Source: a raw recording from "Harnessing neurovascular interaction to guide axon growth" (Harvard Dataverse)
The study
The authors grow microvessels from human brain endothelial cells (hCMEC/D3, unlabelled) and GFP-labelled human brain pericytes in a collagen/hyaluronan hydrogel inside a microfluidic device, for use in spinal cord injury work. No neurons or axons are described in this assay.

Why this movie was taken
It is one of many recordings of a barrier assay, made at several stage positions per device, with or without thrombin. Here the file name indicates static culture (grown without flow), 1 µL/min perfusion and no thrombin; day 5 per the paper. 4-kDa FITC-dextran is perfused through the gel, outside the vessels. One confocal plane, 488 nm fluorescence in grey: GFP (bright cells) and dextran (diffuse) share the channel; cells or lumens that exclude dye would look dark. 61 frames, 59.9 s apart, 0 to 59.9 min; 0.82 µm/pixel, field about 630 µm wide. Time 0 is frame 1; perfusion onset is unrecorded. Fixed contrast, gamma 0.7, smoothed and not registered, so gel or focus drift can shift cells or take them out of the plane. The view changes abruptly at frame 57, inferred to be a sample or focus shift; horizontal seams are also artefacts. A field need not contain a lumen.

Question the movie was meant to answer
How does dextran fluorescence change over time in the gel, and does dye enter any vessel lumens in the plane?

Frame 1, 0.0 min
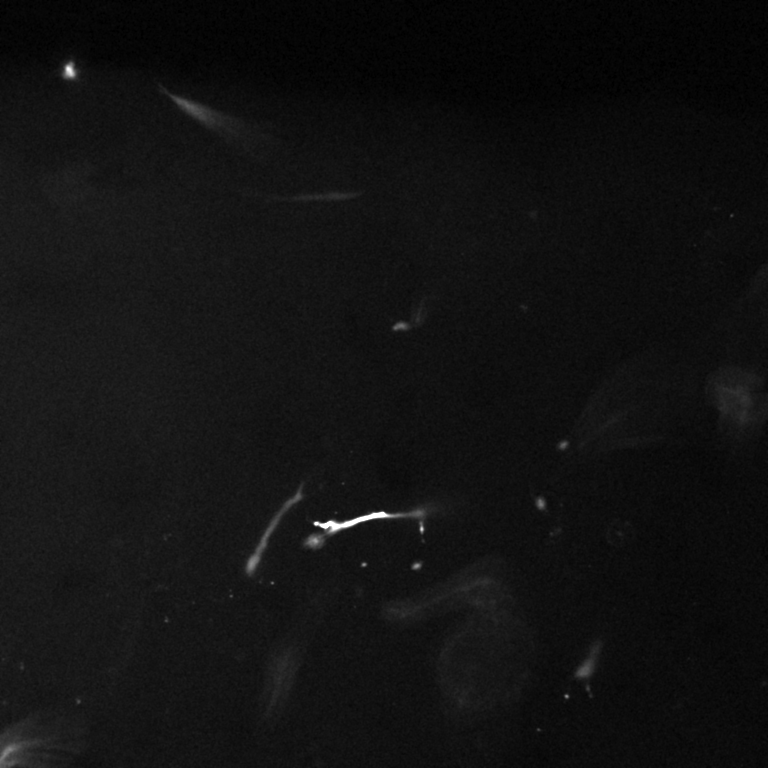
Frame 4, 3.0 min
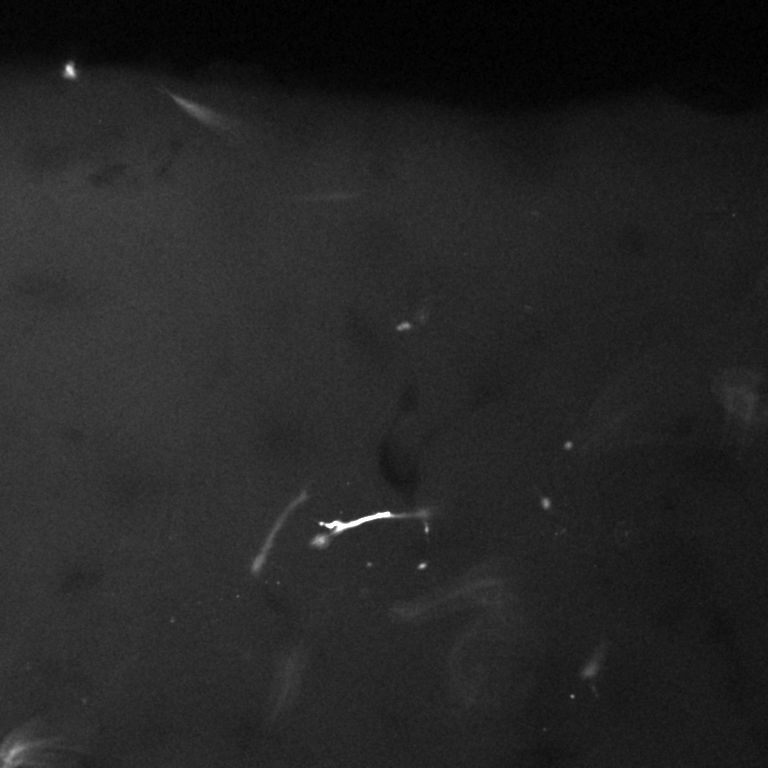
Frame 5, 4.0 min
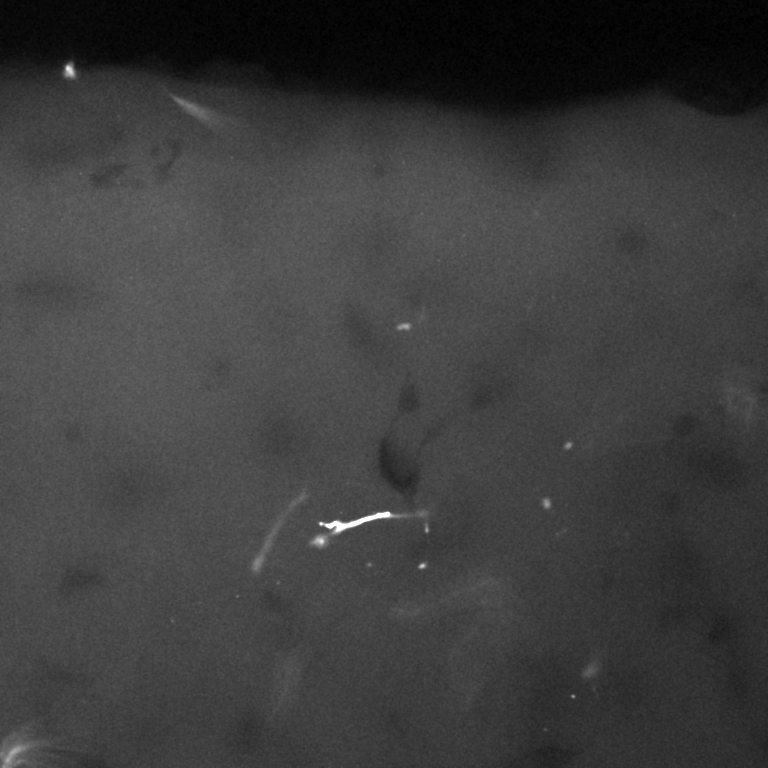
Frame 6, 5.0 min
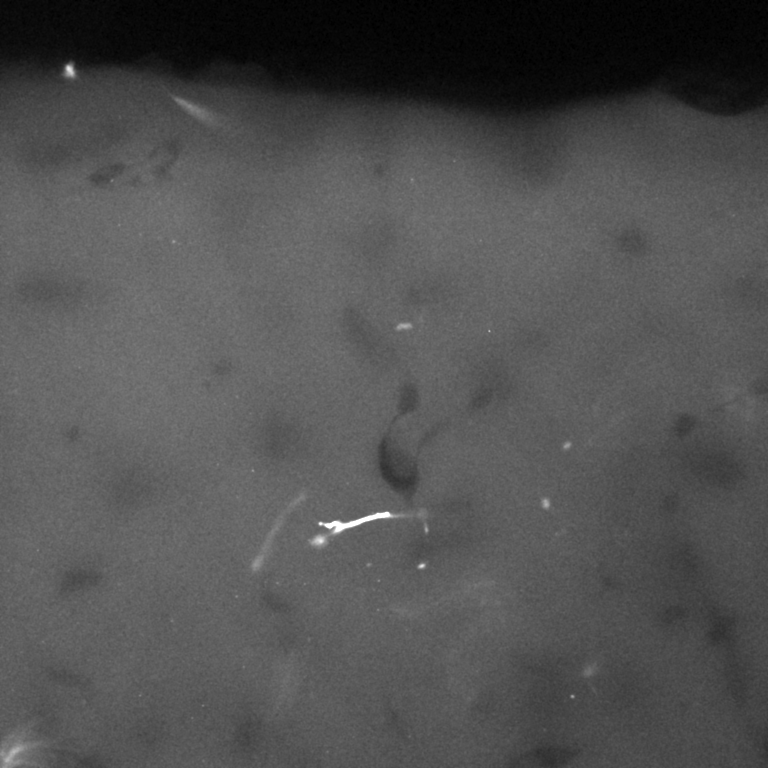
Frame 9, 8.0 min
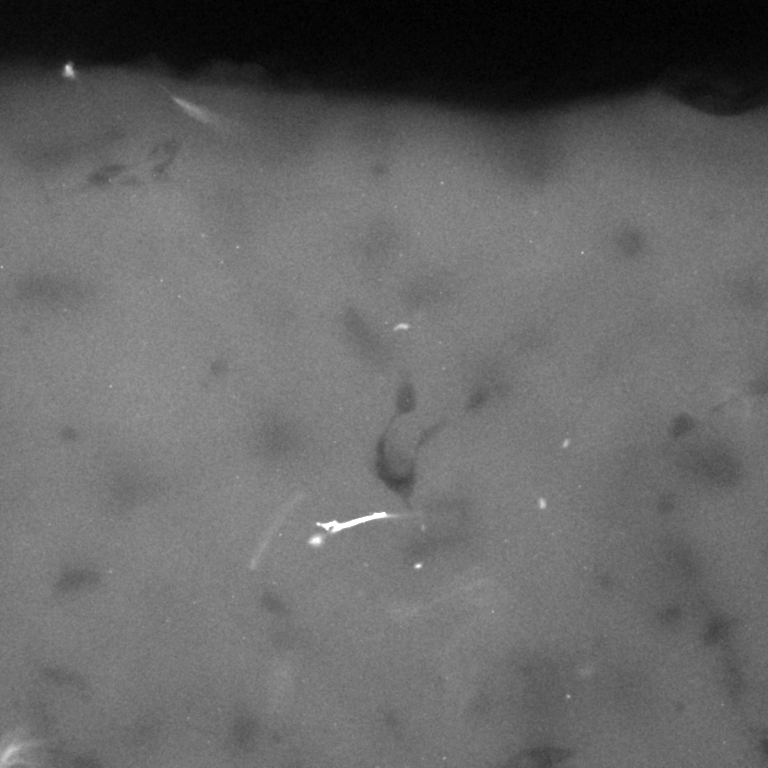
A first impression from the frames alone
Dim GFP pericytes turn into dark cells as dextran loads. Frames: three cells that start brighter than the gel become darker than it at unchanged positions and curvature, at different times (about 6-8, 10 and 20 min in the notes). Knowledge: intact cells exclude dextran, so when dye haze exceeds a cell's GFP its contrast must reverse. Inference: 'dark means unlabelled endothelium' fails in this one-channel assay, and the reversal time ranks cells by GFP brightness and how much of the optical section they fill. Early bleaching probably adds to it.

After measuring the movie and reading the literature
Fading green cells become dye shadows
In this one-colour movie three faint green-labelled cells turn into dark outlines in the same place as green dye fills the gel around them, and their own green signal seems to fade too, so a dark cell late in the movie need not be an unlabelled one.

What is untested comes first: there is no second colour, no dye-free run of these cells and no viability signal, so why the cells fade is open.

What is seen is firm. Three of three named GFP cells invert. After correcting a transient 5-6 px shift, contrast turns negative at frames 20, 8 and 11 and ends at -23, -16 and -23 units, within a pixel of the original bright ridge. The reader's observation and times hold. In the field as a whole 12 of 26 GFP objects go negative and 6 of 26 brighten, so this is common but not general.

The biology is modest. These cells keep 4-kDa dextran out and cast a shadow when the gel brightens in their own channel. Sixteen unlabelled dark shapes show the simple case: contrast grows in near proportion to gel signal, with a late/early slope ratio of 0.70-1.24. The three labelled cells have ratios of 1.78-2.34: their contrast keeps falling when dye rises slowly, as if their own signal is also being lost. Two of three lose more light in the first two minutes than the gel gains.

Evidence against a clean account: the fading term also slightly improves fits in 12 of 16 controls; only one of three cells still falls when the gel is flat; the slope contrast shrinks if the stated display gamma is wrong; the small lower-right shadow is wider than the bright cell. So "dye shadow plus fading" is the best account, about 80%, but the split between the two is model-based. The reader's "dye haze exceeds GFP" is right in sign and incomplete: fading looks like a main partner. The ranking claim, that reversal time orders cells by brightness, is not supported (rho 0.50, p=0.10, n=12).

Two of five other movies show one small case each, neither as clean; a low-dye movie shows none of 16. Fading is very unequal between cells. In a thrombin movie one bright cell faded almost to the gel while a neighbour brightened. That weakens uniform bleaching, but saturation, depth and focus remain possible, so bleaching is kept at about 50%.

The source paper, in the passages read, does not discuss this overlap. Shadow-imaging work already says one-colour separation works only while cells outshine the dye (PMC10902105). What remains is a live example and a caution: frame 1, not the late frames, should be used to decide which cells here are pericytes.

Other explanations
1. Exclusion with constant GFP (the reader's main mechanism). For: late phase is near linear (R2 0.98-0.99). Against: slope doubling and early loss. About 12% as the whole story.
2. GFP loss alone. Cannot give negative contrast; rejected as sole cause.
3. Focus drift, or another dark cell at a different depth. For: 5-6 px excursion at frames 4-6; upper-left spot moves differently; wider lower-right shadow. Against: ridge match of 0-1 px in 3 of 3 and smooth traces. About 8% as main cause, likely contributor to the frame 1-3 drop.
4. Cell-specific loss (leak, injury, acid quenching) rather than light dose. For: very unequal fading within fields. In the thrombin movie a long cell falls from 196 (frame 28) to 70 (frame 42) and 23 (frame 61) while a neighbouring arc-shaped cell rises from 78 to 102 to 113. Bright cells in n2_field01/07 drop about 2-12 units over a 6.4-min unrecorded gap, against prior rates of 0.2-1.4 per frame. Against: thrombin, saturation (clipping can hide earlier fading), dye haze and depth confound the first; refocusing or unrecorded exposure, and a gel step up, confound the second. About 30%.
5. Dye entering cells. Would raise contrast, so cannot explain reversal; may explain brightening hazy objects, as may focus.

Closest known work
Nearest: PMC10902105 (opened), shadow-imaging review: GFP cells and extracellular dye can be imaged in one colour on one detector and separated by brightness, if cells are brighter than the dye. Same: the condition whose failure is seen here. Left as new: only a live example of three cells crossing that limit as dye loads and signal fades.
PMC8341626 (opened): interstitial FITC-dextran as negative contrast; labelled cells bleach while perfused dye is replenished. Same ingredients, but dye and label in different colours.
PMC10570379 (abstract only): shadow imaging of brain tissue; same principle, no reversal in the abstract.
PMC3528736 (abstract only): vitamins in media speed EGFP bleaching; possible aid to fading, untested here.

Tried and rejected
Fixed unregistered masks: false dip at frames 4-6 and several misplaced windows; replaced.
Brightness ranks reversal time: the three named cells follow it, but among 12 reversing objects Spearman rho is 0.50 (p=0.10) and over 26 it is 0.10 (p=0.63). Not supported as a rule.
One straight line predicts crossing: late lines extrapolate to 43.8, 12.8, 21.3 at frame 1 against observed 41.3, 7.2, 21.9; end points roughly fit, intermediate frames depart.
Plateau test: positive in 1 of 3 cells.
Pause test, scan dose versus elapsed time: inconclusive.
A first hand-placed dark control gave ratio about 1.45 at gamma 0.7, above the 16 segmented controls (0.70-1.24); it used a coarse one-sided background.
Automatic counts in n2_field01: partly drift.

